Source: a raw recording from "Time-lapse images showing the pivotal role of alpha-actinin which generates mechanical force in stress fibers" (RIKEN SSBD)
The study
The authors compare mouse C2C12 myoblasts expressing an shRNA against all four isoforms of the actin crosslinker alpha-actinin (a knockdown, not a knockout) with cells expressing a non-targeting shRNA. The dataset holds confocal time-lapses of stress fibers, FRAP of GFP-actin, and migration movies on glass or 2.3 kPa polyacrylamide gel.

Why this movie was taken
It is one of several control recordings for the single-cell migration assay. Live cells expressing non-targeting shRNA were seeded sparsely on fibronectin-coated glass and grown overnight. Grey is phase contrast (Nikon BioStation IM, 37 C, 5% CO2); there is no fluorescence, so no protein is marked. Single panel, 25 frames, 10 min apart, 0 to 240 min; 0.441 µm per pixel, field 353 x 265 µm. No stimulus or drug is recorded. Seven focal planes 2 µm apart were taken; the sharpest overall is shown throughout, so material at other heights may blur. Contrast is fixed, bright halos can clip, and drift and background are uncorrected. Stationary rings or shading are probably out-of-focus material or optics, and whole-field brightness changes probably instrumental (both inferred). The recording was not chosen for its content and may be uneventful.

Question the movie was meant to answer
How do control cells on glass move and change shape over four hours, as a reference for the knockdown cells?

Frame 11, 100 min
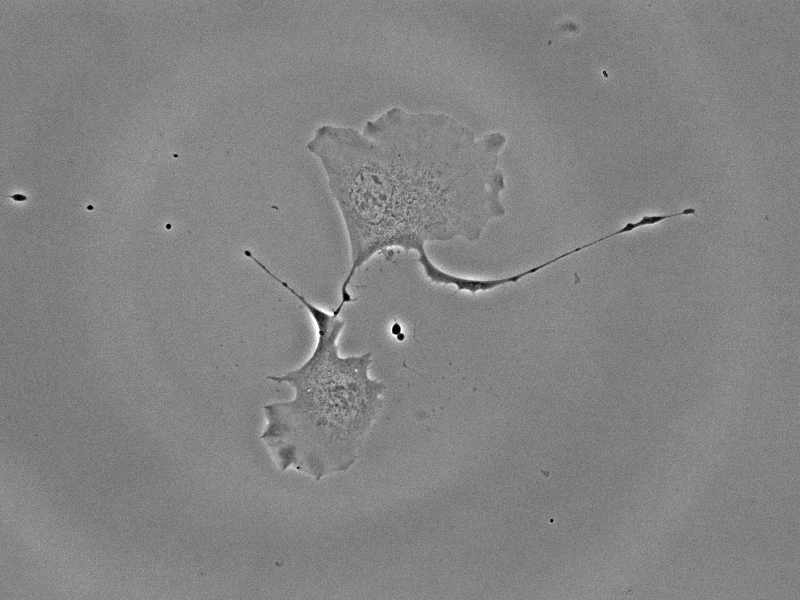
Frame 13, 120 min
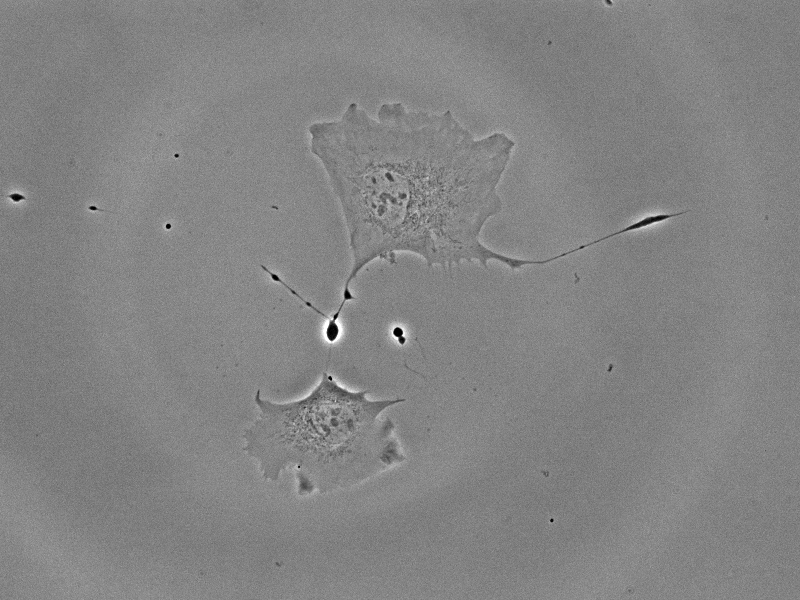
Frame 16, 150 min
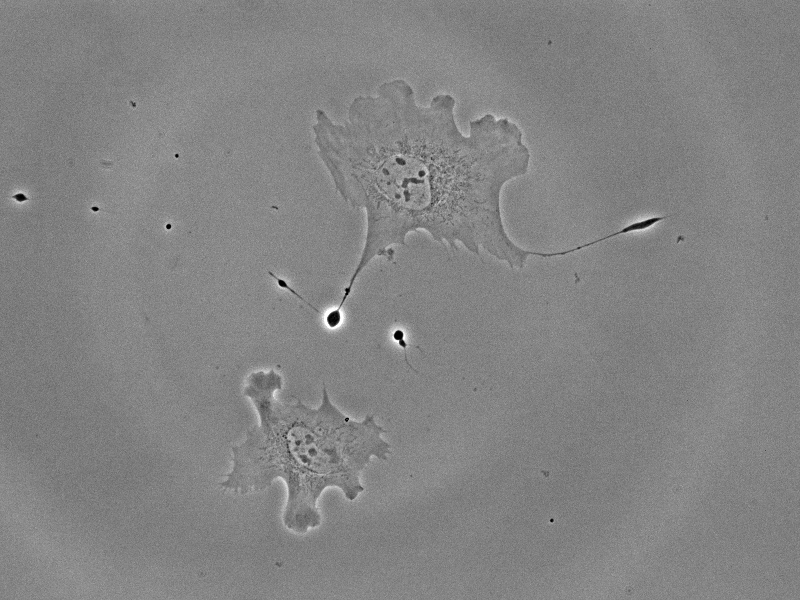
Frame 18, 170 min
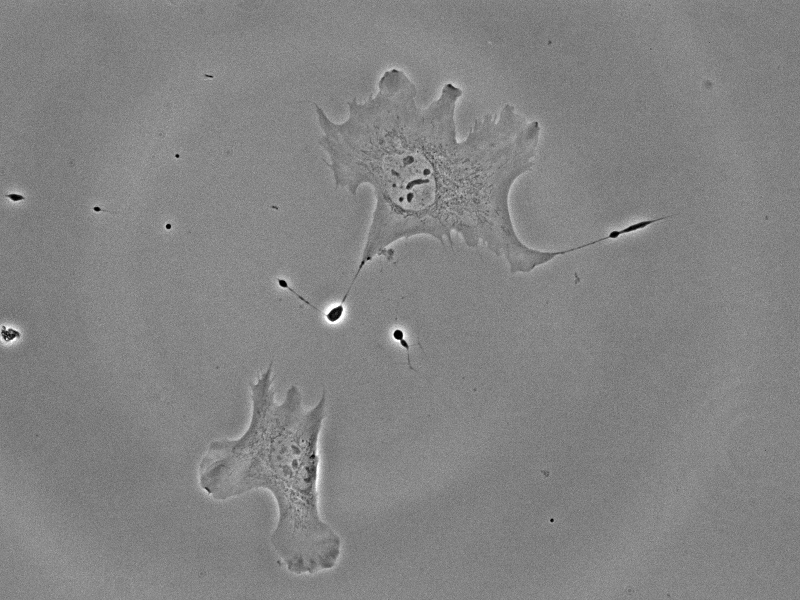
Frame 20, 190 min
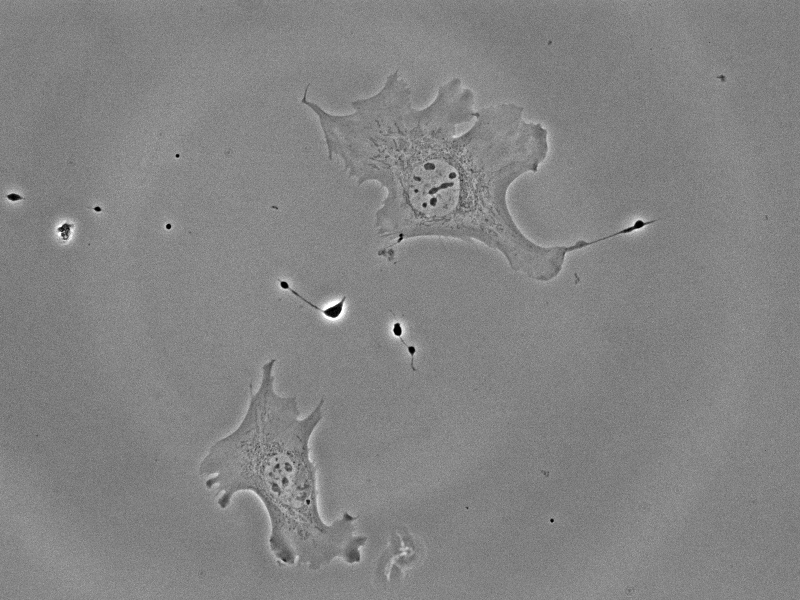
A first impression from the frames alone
Division leaves a third body: a piece of one daughter tethered to the other, then abandoned by both. Seen: the lower daughter's rear wedge and old process round into a bead by 110 min. Her thread is not visible from 130 min, while the bead stays tied to the upper daughter until that link gaps at about 180 min. The fragment persists to 240 min with no visible nucleus. Both visible breaks lie on tethers, and no break at the bridge itself was resolved. Inference: if the bridge was still open, the fragment could have been cytoplasmically continuous with the sister. Sister separation by rear traction may therefore selectively remove cytoplasm and membrane from one daughter. Ordinary tail rupture after unseen abscission is the simpler alternative.

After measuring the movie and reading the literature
Dividing cell leaves a tail fragment between daughters
In one division, as two sister muscle-precursor cells crawled apart, a small piece of one cell's rear stayed behind, remained tied to the sister for about an hour and was then left on the glass; why this happened, and whether the sisters' insides were still connected, could not be tested.

Untested first: whether the bridge was open, whether the fragment held DNA, and what force tore it. Phase contrast cannot answer these, so the proposed continuity and selective removal are not supported by a test.

Seen in one division: a control myoblast divides at about 60-70 min while keeping long processes. At 90-100 min the lower daughter's rear wedge, her old left process and a thread to her sister meet at one point. As she moves down, the wedge rounds into a dark bead by 110 min. Her own thread is clear at 110 min, faint at 120 and undetectable from 130. The sister's thread is visible to 170 min and within background at 180. A neighbouring thread and a fixed speck keep their contrast throughout, so general defocus is not the reason. The bead persists to 240 min with an outline near 26-30 um2. The first reader's observation is right.

The likeliest account is a torn tail that was also attached at the bridge. A cell in NT_7 that did not divide turns a protrusion into a similar, smaller bead, and the mother in the main movie already had beads along her trail before mitosis. This support is limited. The NT_7 bead is under half the outline area and is still faintly tethered at the end; loose bodies in ACTKD_6 and NT_12 were there at frame 1; ACTKD2_6 shows none abandoned. So the whole sequence was seen in 0 of 5 other movies, with or without division.

Counts also speak against a general division effect: 1 of 2 followed divisions left such a fragment, the other only a speck. A pull by the sister is only inferred. The bead rose about 8 um between 120 and 170 min, but slowed before her thread gapped, and its path also fits the old process. Flat outline area gives no sign of flow from the sister, though small flows would be missed.

The record says nothing of this, and the paper was not found. The nearest opened source, PMC9730121, reviews traction, mechanical rupture of the bridge and cytofission. What remains as new is a single example of a piece of rear left between sisters after both tethers go. Single-plane, 10 min sampling may shift break times but cannot have made the bead. A photoactivated cytosolic dye in the sister at 110-170 min, with DNA and midbody labels, would decide between the accounts.

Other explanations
1. Open-bridge fragment, cytoplasm continuous with the sister (about 15-25%; can coexist with the best explanation). For: a thread present since division links bead and sister. Against: outline area flat for 50 min at four thresholds, which is insensitive to small flow; abscission may have come first. In NT_12 the bridge is thin at 80 min and no longer clear at 90-100 min, 50-70 min after anaphase.
2. Division-specific third body without an open bridge, i.e. the bridge is a mechanical anchor that helps tear the rear (about 20%). For: position and timing. Against: 0 of 1 other division.
3. Regulated selective removal of cytoplasm (under 3%): one event, no content marker.
4. Midbody remnant alone (under 5%): reviewed at up to 1-2 um, body here about 7 x 5 um and formed from the wedge. A small midbody elsewhere on the thread is possible.
5. Migrasome (under 5%): 0.5-3 um, smaller than this bead.
6. Floating or apoptotic debris (under 2%): origin from the cell was followed. The dark body at (397,332) shed near the furrow at 70-80 min is separate, of unknown nature.
7. Imaging artefact for the bead (under 1%); for exact thread-loss times, about 10%, because only one of seven planes was kept and a lifted thread could vanish.

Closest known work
Nearest opened: PMC9730121 (passages), review: daughters pull on the bridge, fibroblast bridges may rupture mechanically when cells migrate far apart, and traction can split cells (cytofission). Same: traction parts two daughters joined by a thread. Left as new: one example of an anucleate-looking piece of rear staying between the sisters after both tethers go; not in the passages read.
PMC11187097 (opened), migrasomes on retraction fibres: same idea of material left on threads; smaller, not division-linked.
PMC13435825 (opened), midbody remnants: division leaves a body, but it is the 1-2 um midbody.
PMC2978680 (opened), ACTN4-knockdown fibroblasts with tail-like structures: no such fragment in passages read.
PMC12376581 and PMC11042361 (not opened, abstract only): tumour cells shed nucleus-free fragments in narrow channels; different forces.

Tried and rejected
Withdrawn after recheck: that the bead slowed because the sister thread parted (it slowed by 160 min, before the gap); that ordinary abandoned beads occur in 4 of 5 movies (only NT_7 shows formation, none shows detachment; ACTKD2_6 has none); that the NT_7 bead detached (faint thread at 240 min).
Cell-area segmentation merged or broke the daughters, so no fraction of cell is given. Volume rejected because of halo and saturation. Speck size in NT_12 failed. Upper-thread displaced nulls at 160-170 min were contaminated. Searches for a division-linked third fragment found no direct match; open abstracts only.
Excerpting: 10 min sampling fixes breaks only to an interval and cannot link nodes; one plane of seven is kept, no projection or averaging is described. These could shift apparent break times or hide thin threads, but could not create the bead.

